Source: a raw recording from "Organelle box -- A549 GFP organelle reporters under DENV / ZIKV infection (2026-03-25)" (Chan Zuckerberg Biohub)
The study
Live A549 human lung adenocarcinoma cells, each well carrying one GFP-tagged organelle marker (NPM1, H2BC21, ACTB, SLC3A2 or G3BP1), were imaged in 3D every 6 h on a spinning-disk confocal, in two uninfected wells, a Dengue-infected well and a Zika-infected well per marker.

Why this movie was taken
It is one field of many in a systematic collection, not chosen for what it shows; it may be uneventful. Well D4, Zika virus added; dose not given. Left panel: GFP-SLC3A2, a plasma membrane marker, shown as the archive's maximum projection (may not span the cells' full depth), gamma 0.7, fixed contrast; brightest parts can saturate. Right panel: label-free phase of the same field, one plane, reconstructed from brightfield. No channel reports which cells are infected. 0.353 µm per pixel. Only 4 frames, at 0, 6, 12 and 18 h after the first frame; filming began a few hours after virus was added, exact delay not stated. Cells can move, divide or detach unseen between frames. No correction for bleaching, drift or focus was added. Other fields of this well may overlap; uninfected (A4, B4) and Dengue (C4) wells are the comparisons.

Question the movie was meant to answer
Do the distribution and brightness of the plasma membrane marker, and the shape, number and arrangement of the cells, change over 18 h in a Zika-exposed well, and if so how?

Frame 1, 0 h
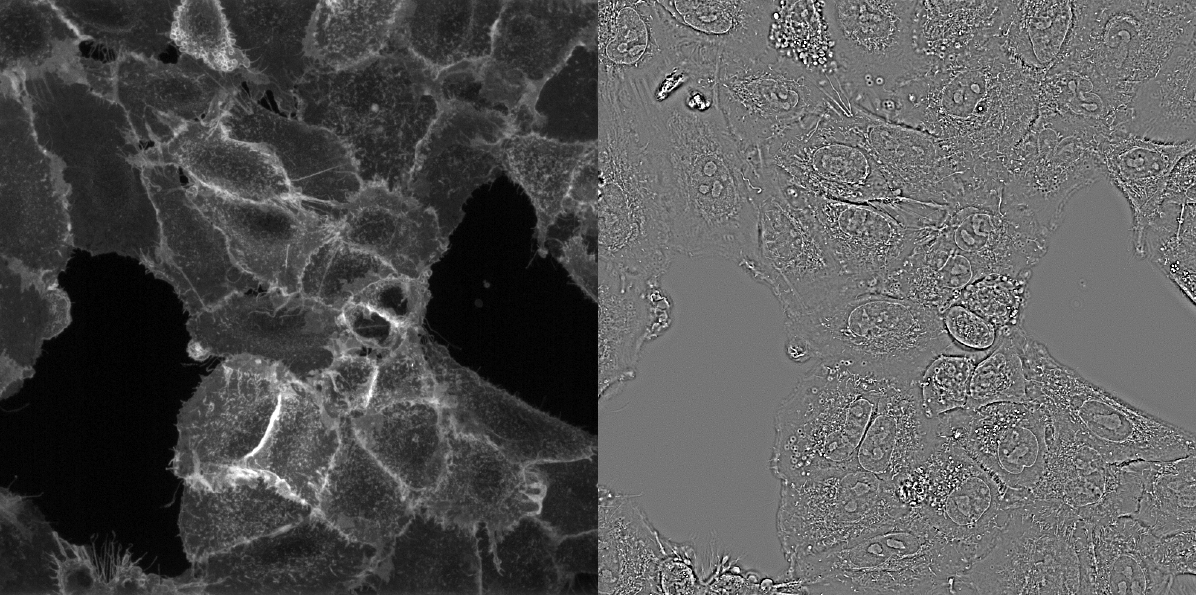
These A549 lung epithelial cells carry GFP on SLC3A2 (CD98hc), a single-pass glycoprotein that brings amino acid transporters such as LAT1 to the cell surface and supports integrin signalling, so the marker traces the plasma membrane. In other work, Zika enters by endocytosis, replicates on remodelled ER and can cause vacuolation, rounding and death. The experiment asks whether surface marker and cell arrangement change as exposure continues.

Now the cells are mostly spread and attached in an incomplete sheet around two large cell-free areas. SLC3A2 outlines them and speckles their surfaces, probably on microvilli and membrane ruffles, while thin protrusions or retraction fibres fringe some free edges. The marker is strongest along a few straight contacts, where two upright membranes add up in the projection; these pairs may be recent daughters. Expression also varies between neighbours. Two compact central cells appear hollow, probably because they are taller and their tops lie outside the projected depth.

Most nuclei are smooth-edged with clear nucleoli. A few cells are packed with phase-contrasting granules or vacuoles, including a marker-bright one at the upper edge. That could reflect stress, lipid storage or early infection; without an infection reporter, this frame cannot distinguish them.

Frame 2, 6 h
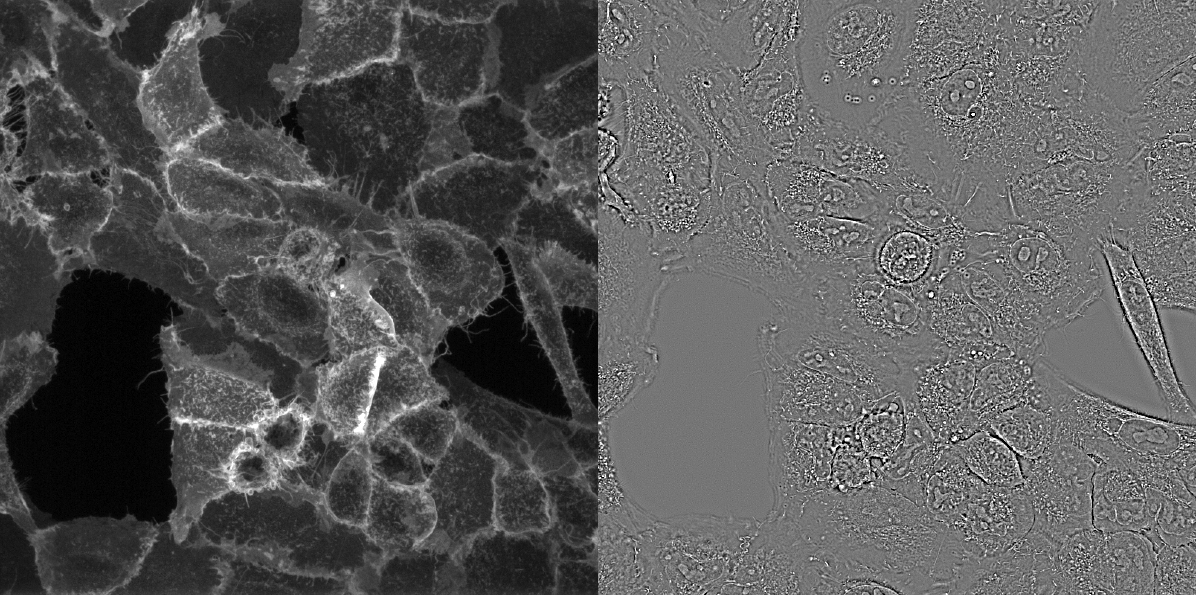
The sheet is still motile and well attached, and its cells are closing the open space rather than leaving it. Cells have extended into both gaps, one from below the left gap, and a spindle-shaped cell now lies in the right one. Fine membrane fibres along that margin are probably filopodia or retraction fibres left by moving edges.

The pair sharing a bright, straight SLC3A2 contact near the centre appears to persist. Both cells are broader and their contact is longer, which fits daughters respreading after division, though the division itself was not seen. The two hollow cells beside them are no longer compact, and spread, marker-rich cells occupy their place, so they may have flattened.

New compact cells have appeared: one sharply rounded in phase, and an adjacent pair with knobbly, SLC3A2-rich rims. Mitosis and early respreading, or stress-related rounding and blebbing, could each explain them. SLC3A2 remains at the surface elsewhere, so there is no field-wide cytopathic change yet.

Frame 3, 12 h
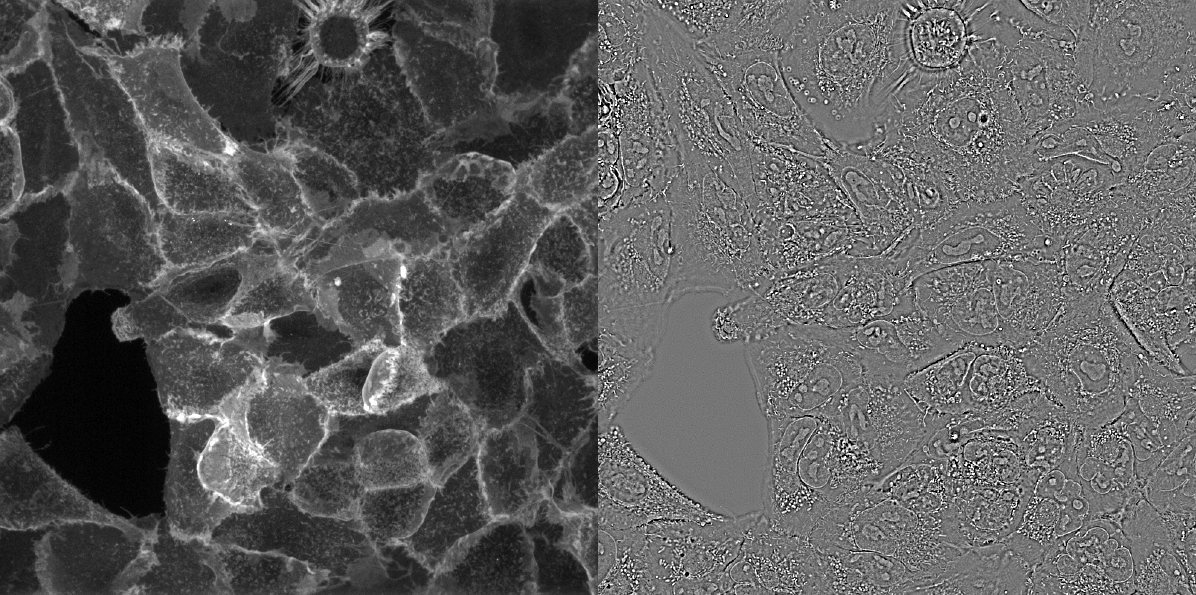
The sheet keeps closing its open space, from about 11% to 6% of the field, mainly by cells spreading and moving inward. The right gap is down to slivers, and the left one has narrowed as cells advance from above and below; one pushes a blunt, granule-filled lobe into it. Exposure to virus has not stopped adhesion or migration here.

A newly rounded cell at the upper edge stays tethered by radiating SLC3A2-lined retraction fibres, the usual anchorage of a mitotic cell, so division is the likeliest reading, though its chromosomes cannot be seen. The knobbly pair has been replaced by spread, marker-rich cells, probably the same ones, which favours division and respreading over death.

The bright-contact pair probably persists, but its upright seam is now an oblique fold, as if one cell overlaps the other; the flattened pair above it meets at an upright, SLC3A2-rich contact. Several nuclei, mostly in the lower right, are lobed or wrap around granular zones. A scalloped upper-right cell has its pockets beside a nucleus drawn into petal-like lobes, so they may follow the nucleus rather than vacuoles. Zika builds a replication compartment beside the nucleus in other human cells (PMC13517270), but uninfected A549 cells here also include lobed nuclei, so a viral cause is only a guess. SLC3A2 still outlines the cells, with no widespread rounding or loss.

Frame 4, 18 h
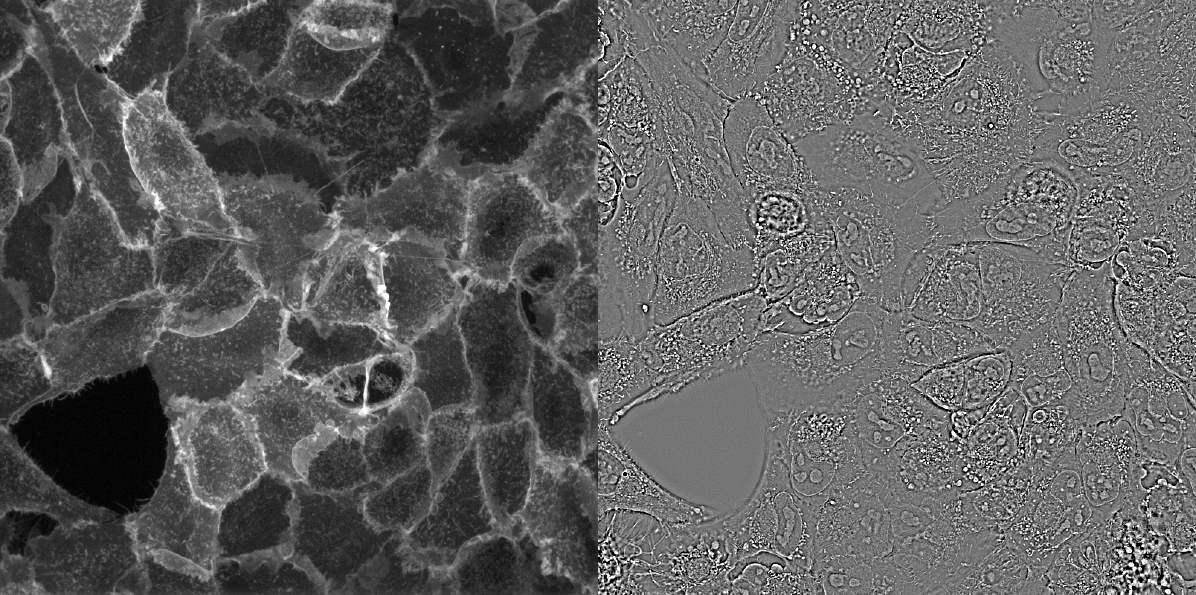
The sheet goes on closing its wound-like gap, from about 6% to 4% of the field, so adhesion and motility persist through 18 h in this virus-exposed well. An elongated cell now spans the upper part of the left gap, its free edge fringed with fine SLC3A2-lined protrusions, and the granule-filled lobe there is gone. Neighbours extend broad, flat lamellae that partly overlap other cells.

The tethered round cell has lost its retraction fibres, and spread or compact marker-rich cells occupy its place, which fits mitotic exit without proving it. Near the centre, the pair with the oblique fold has become a compact, hollow-looking oval split by a straight SLC3A2-rich wall, within about 7 µm of the fold. These are probably the same two cells, drawn up taller, rather than newborn daughters. The pair just above keeps its upright contact, now beaded.

In phase, a small round granular body lacks a matching SLC3A2 outline, so it probably sits above the projected depth and could be dividing, stressed or dying. A granule-packed cell near the earlier scalloped one is bounded by membrane, its granules massed against the nucleus, and a few other nuclei remain lobed around granules. Stress, storage or viral remodelling could each do this. SLC3A2 remains at the surface elsewhere; the field neither proves nor excludes infection.

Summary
SLC3A2 (CD98hc) carries amino acid transporters to the surface and supports integrin signalling, so the marker follows the membrane as these A549 cells adhere, crawl and divide. At 0 h they form an incomplete sheet around two large gaps, with uneven marker levels between neighbours. Open space falls from about 19% of the field to 11% at 6 h, 6% at 12 h and 4% at 18 h. The right gap is down to slivers by 12 h; the left one still keeps about a third of its starting area at 18 h, bordered by an elongated cell.

Some cells round while the sheet closes. Compact cells with knobbly rims at 6 h have given way to spread, marker-rich cells at 12 h, and a round cell tethered by retraction fibres at 12 h is gone at 18 h, with spread or compact cells in its place. Mitosis and respreading probably explain these, though six-hour gaps hide the divisions. Two neighbouring central pairs can probably be followed throughout: the upper starts compact and flattens by 6 h; the lower spreads by 6 h and is a compact oval at 18 h. Granular cells recur without spreading through the sheet, and several nuclei are lobed around granular zones at 12 and 18 h.

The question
Partly answered. Arrangement clearly changes: cells cover most of the open space. Later frames also hold more small, packed outlines, but division cannot be separated from cells moving in. Individual cells round and flatten. SLC3A2 stays at the surface throughout; its strongest signal shifts between contacts, folds and compact cells, with no field-wide loss or evident internalisation. Its median brightness over cell-covered area rises by about 30% from 0 to 18 h. Three uninfected fields rise by about 13 to 35% and also fill in, so neither change points to Zika; crowding, focus and projection depth could contribute. In other work, A549 layers infected with Zika began to lose impedance around 24 h after infection (PMC9431523), so this movie may end too early for overt damage. The movie cannot attribute anything to Zika, since infected cells are unmarked and only a few comparison fields were examined.

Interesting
1. Straight, very bright SLC3A2 contacts persist within pairs: the lower central pair has one at 0 and 6 h, a fold at 12 h and a wall at 18 h. They may be tall interfaces between cells that stay together long after any division, or sites where CD98hc is enriched. Stacked membranes are the simpler explanation; confidence in enrichment is low. Compare SLC3A2 with a membrane dye in 3D, imaging every few minutes through division.

2. Broad lamellae and bright crescents overlap neighbours at 12 and 18 h, even as free space disappears. The carcinoma cells may crawl over or under each other, reflecting weak contact inhibition. Overlap is fairly likely; the cause is uncertain. Mosaic labelling, full z-stacks and junction staining in infected and uninfected wells would test it.

3. Some nuclei are lobed, a few into petal-like shapes, around granular zones at 12 and 18 h, and granule-packed cells appear from 0 h. Zika makes a replication compartment beside the nucleus in other human cells (PMC13517270), which could indent it; crowding, lysosomes or lipid droplets are alternatives. Confidence in a viral cause is low, because granule-packed cells and lobed nuclei also occur in uninfected fields. Stain for Zika envelope protein, lamin, neutral lipid and LAMP1, and score nuclei blind in D4, A4, B4 and C4.

